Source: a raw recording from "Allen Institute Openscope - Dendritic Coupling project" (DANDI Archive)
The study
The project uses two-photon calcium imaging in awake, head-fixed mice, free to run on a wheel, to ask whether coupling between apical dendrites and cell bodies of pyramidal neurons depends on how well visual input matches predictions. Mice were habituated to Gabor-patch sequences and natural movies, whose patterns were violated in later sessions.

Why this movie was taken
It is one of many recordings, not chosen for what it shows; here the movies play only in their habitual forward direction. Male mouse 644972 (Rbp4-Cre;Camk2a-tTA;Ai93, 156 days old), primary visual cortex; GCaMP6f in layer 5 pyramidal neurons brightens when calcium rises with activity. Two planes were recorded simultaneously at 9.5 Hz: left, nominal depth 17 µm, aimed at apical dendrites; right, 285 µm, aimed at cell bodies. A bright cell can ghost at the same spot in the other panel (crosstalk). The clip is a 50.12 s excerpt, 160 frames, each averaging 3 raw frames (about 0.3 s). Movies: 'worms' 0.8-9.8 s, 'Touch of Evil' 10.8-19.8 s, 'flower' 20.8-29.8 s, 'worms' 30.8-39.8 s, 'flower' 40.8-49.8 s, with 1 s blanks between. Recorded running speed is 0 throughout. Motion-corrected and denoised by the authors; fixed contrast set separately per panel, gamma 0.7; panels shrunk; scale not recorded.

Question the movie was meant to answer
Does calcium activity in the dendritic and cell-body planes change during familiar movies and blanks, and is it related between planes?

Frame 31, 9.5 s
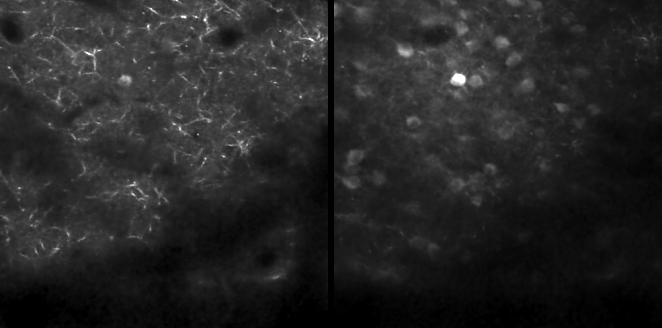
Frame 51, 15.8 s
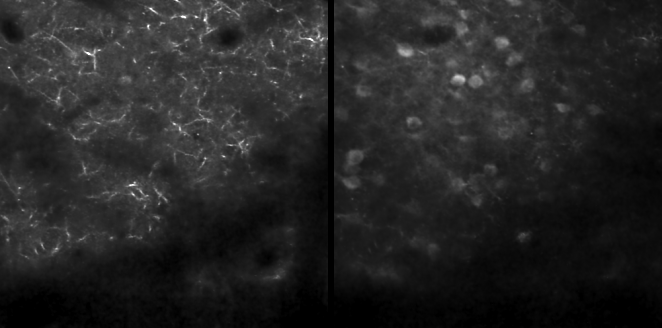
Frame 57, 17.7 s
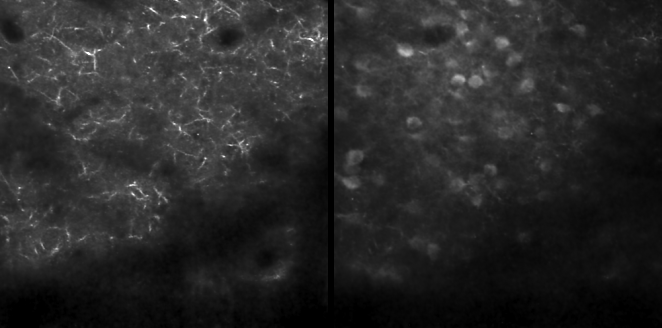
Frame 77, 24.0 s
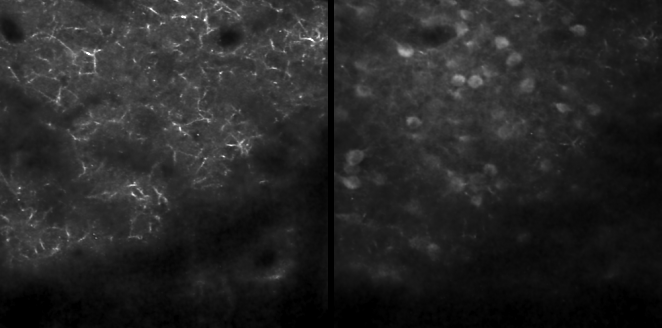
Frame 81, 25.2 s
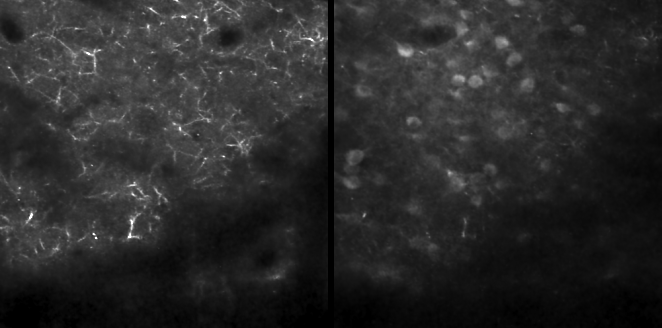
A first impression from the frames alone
One thin tuft dendrite joins the larger surges of one soma but not its later plateau or its weaker burst. Seen: the dendrite flares with the soma at 7.3, 11.7, 29.3-29.6, 32.5 and 47.6 s. It is dark at the 12.6 s peak, through most of the multi-second plateaus, and at the smaller 49.5 s surge. Crosstalk from this soma is unlikely because its ghost lies elsewhere. Inference: this may be one cell whose tuft joins at burst onset and then drops out, through dendritic inhibition, adaptation or sodium-channel inactivation, so coupling would be gated by time within a burst as well as by burst size. Two cells sharing input is the main alternative. Established: tuft invasion by layer 5 spikes is variable.

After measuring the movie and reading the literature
A dendrite joins only some nerve-cell surges
In a still, awake mouse watching films, one thin surface dendrite lit up only during surges of one deeper nerve cell, yet once, within a second, it answered one jump in that cell's signal and ignored the next jump of the same measured size.

The decisive tests could not be run: tracing the branch to its soma needs a depth stack, and the coincidence rate needs the full session. This clip is 480 of 37,456 raw frames. What follows concerns one dendrite-soma pair and three firing epochs.

Layer 5 pyramidal cells send an apical tuft to the cortical surface, and how often somatic firing reaches it is the dataset's central question. The first reader proposed that one dendrite joins one soma's large surges and then drops out.

The pairing holds. The soma clips in the deep panel, so I used its superficial ghost, about 120 pixels from the dendrite. Rises correlate at 0.83 (shifted maximum 0.29), this soma ranks first of 65 deep regions, and nine of nine detected dendritic events fall in its rise frames. It stays first with any one epoch removed; in the last epoch alone other somata fit better.

The dissociation is seen. Of 15 clear somatic steps, the dendrite rose strongly in seven, weakly in three and not in five, two of which may be lag. Equal steps at 11.7 and 12.6 s (+99, +102) gave dendritic changes of +48 and -4, with steady registration. This is a single contrast. It rests on the ghost, which tracks the soma's unclipped rim imperfectly (r 0.82), although the rim also rises there.

Much else fits size gating. Somatic and dendritic increments correlate at 0.65, and a model with faster dendritic decay explains 70% of the variance; it fails most clearly at 12.6 s, predicting 82 where 14 was seen. In the deep panel the joined rise at 47.3 s is larger than the missed one at 49.2 s. Simple onset gating fails, because the branch re-joins seconds into both long episodes.

In another mouse, five correlated segments miss one event of a soma whose other events they join, but that event is smaller at its peak than the complete joined ones. My automatic screens failed their positive control, so nothing is claimed about frequency.

One cell is favoured (about 60%) over co-driven neighbours (about 35%). The mechanism is untested. Averaging and denoising blur timing but are unlikely to give opposite outcomes for equal steps.

The nearest paper opened, PMC6974354, already reports that about 40% of somatic events fade before the distal tuft in V1 layer 5, including some large ones. I found no paper on this dataset. What is left is one suggestive switch within a burst, worth a full-session test.

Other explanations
1. Two cells sharing input (about 35%). For: population event at 47.6 s; better partners in that epoch (r up to 0.99 against 0.85 for the ghost); a soma outside the field cannot be excluded. Against: 1st of 65 with any epoch removed; few other deep risers at 11.7 s (2).

2. Size gating plus faster dendritic decay (explains much). For: increments correlate at 0.65; a decay model reaches R2 0.70; deep-panel steps at 47.3 against 49.2 s; other3. Against: the model predicts 82 at 12.6 s where 14 was seen.

3. Ghost misjudging somatic size. For: rim and ghost disagree at frames 109 and 152. Against, for the key contrast: the rim also rises, 119 to 173, between 11.7 and 12.6 s.

4. Crosstalk. Against: ghost about 120 px away; the edge soma at right (3,8) is quiet at 11.7 and 32.5 s and active at 26, 41 and 49.8 s with the dendrite dark.

5. Motion or focus. Against: stable registration.

6. Processing. Three-frame averaging hides order within 0.3 s, and the authors' denoising could weaken brief events; raw frames are not available, so this was not tested. Opposite outcomes for equal steps 0.9 s apart are unlikely from either. The panels are single planes, not projections. The dendrite clips at its brightest (up to 57% of mask pixels), which understates joined events and not the miss.

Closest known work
PMC6974354 (Francioni 2019; opened) is nearest. Same: awake mouse V1 layer 5, soma and tuft calcium; about 40% of somatic events attenuate before the distal tuft, nearly all tuft events have a somatic partner, decay is faster in dendrites. It reports 'relatively large calcium transients in soma and proximal trunk that were not detected in the distal compartment' and suggests active inhibition. Differs: identified cells; no analysis by position within a burst in the passages read. Left as new: one opposite-outcome pair of equal ghost steps 0.9 s apart.

PMC10860604 (opened in passages): same programme; different cells for soma and dendrite.

PMC13537764 (opened in passages): frontal L5 tuft and soma; discusses later somatic firing uncoupled from the tuft and cites independent hemi-trees.

PMC3812867 and PMC8979587 (abstracts only): adaptation of back-propagation delay in L5; branch-specific failure of back-propagating calcium in L2/3.

Lead from memory, searched for and not found: 'spike-rate accelerometer' gating of back-propagation in CA1.

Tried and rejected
Strict onset gating: rejected by re-joining at 11.7 and 32.5 s. Size gating as the whole rule: contradicted by one equal-step contrast only (11.7 against 12.6 s); not rejected as a partial rule. Decay-only model: overpredicts 12.6 s and underpredicts 47.6 s (26 against 71), though the 47.6 s input may be underestimated by the ghost. First pair screen: too permissive. Stricter screens missed the positive control. Whole-tuft assignment of four more segments: not accepted. Other3 as a case of equal-size failure: withdrawn, because its missed event is smaller at peak than the complete joined ones.

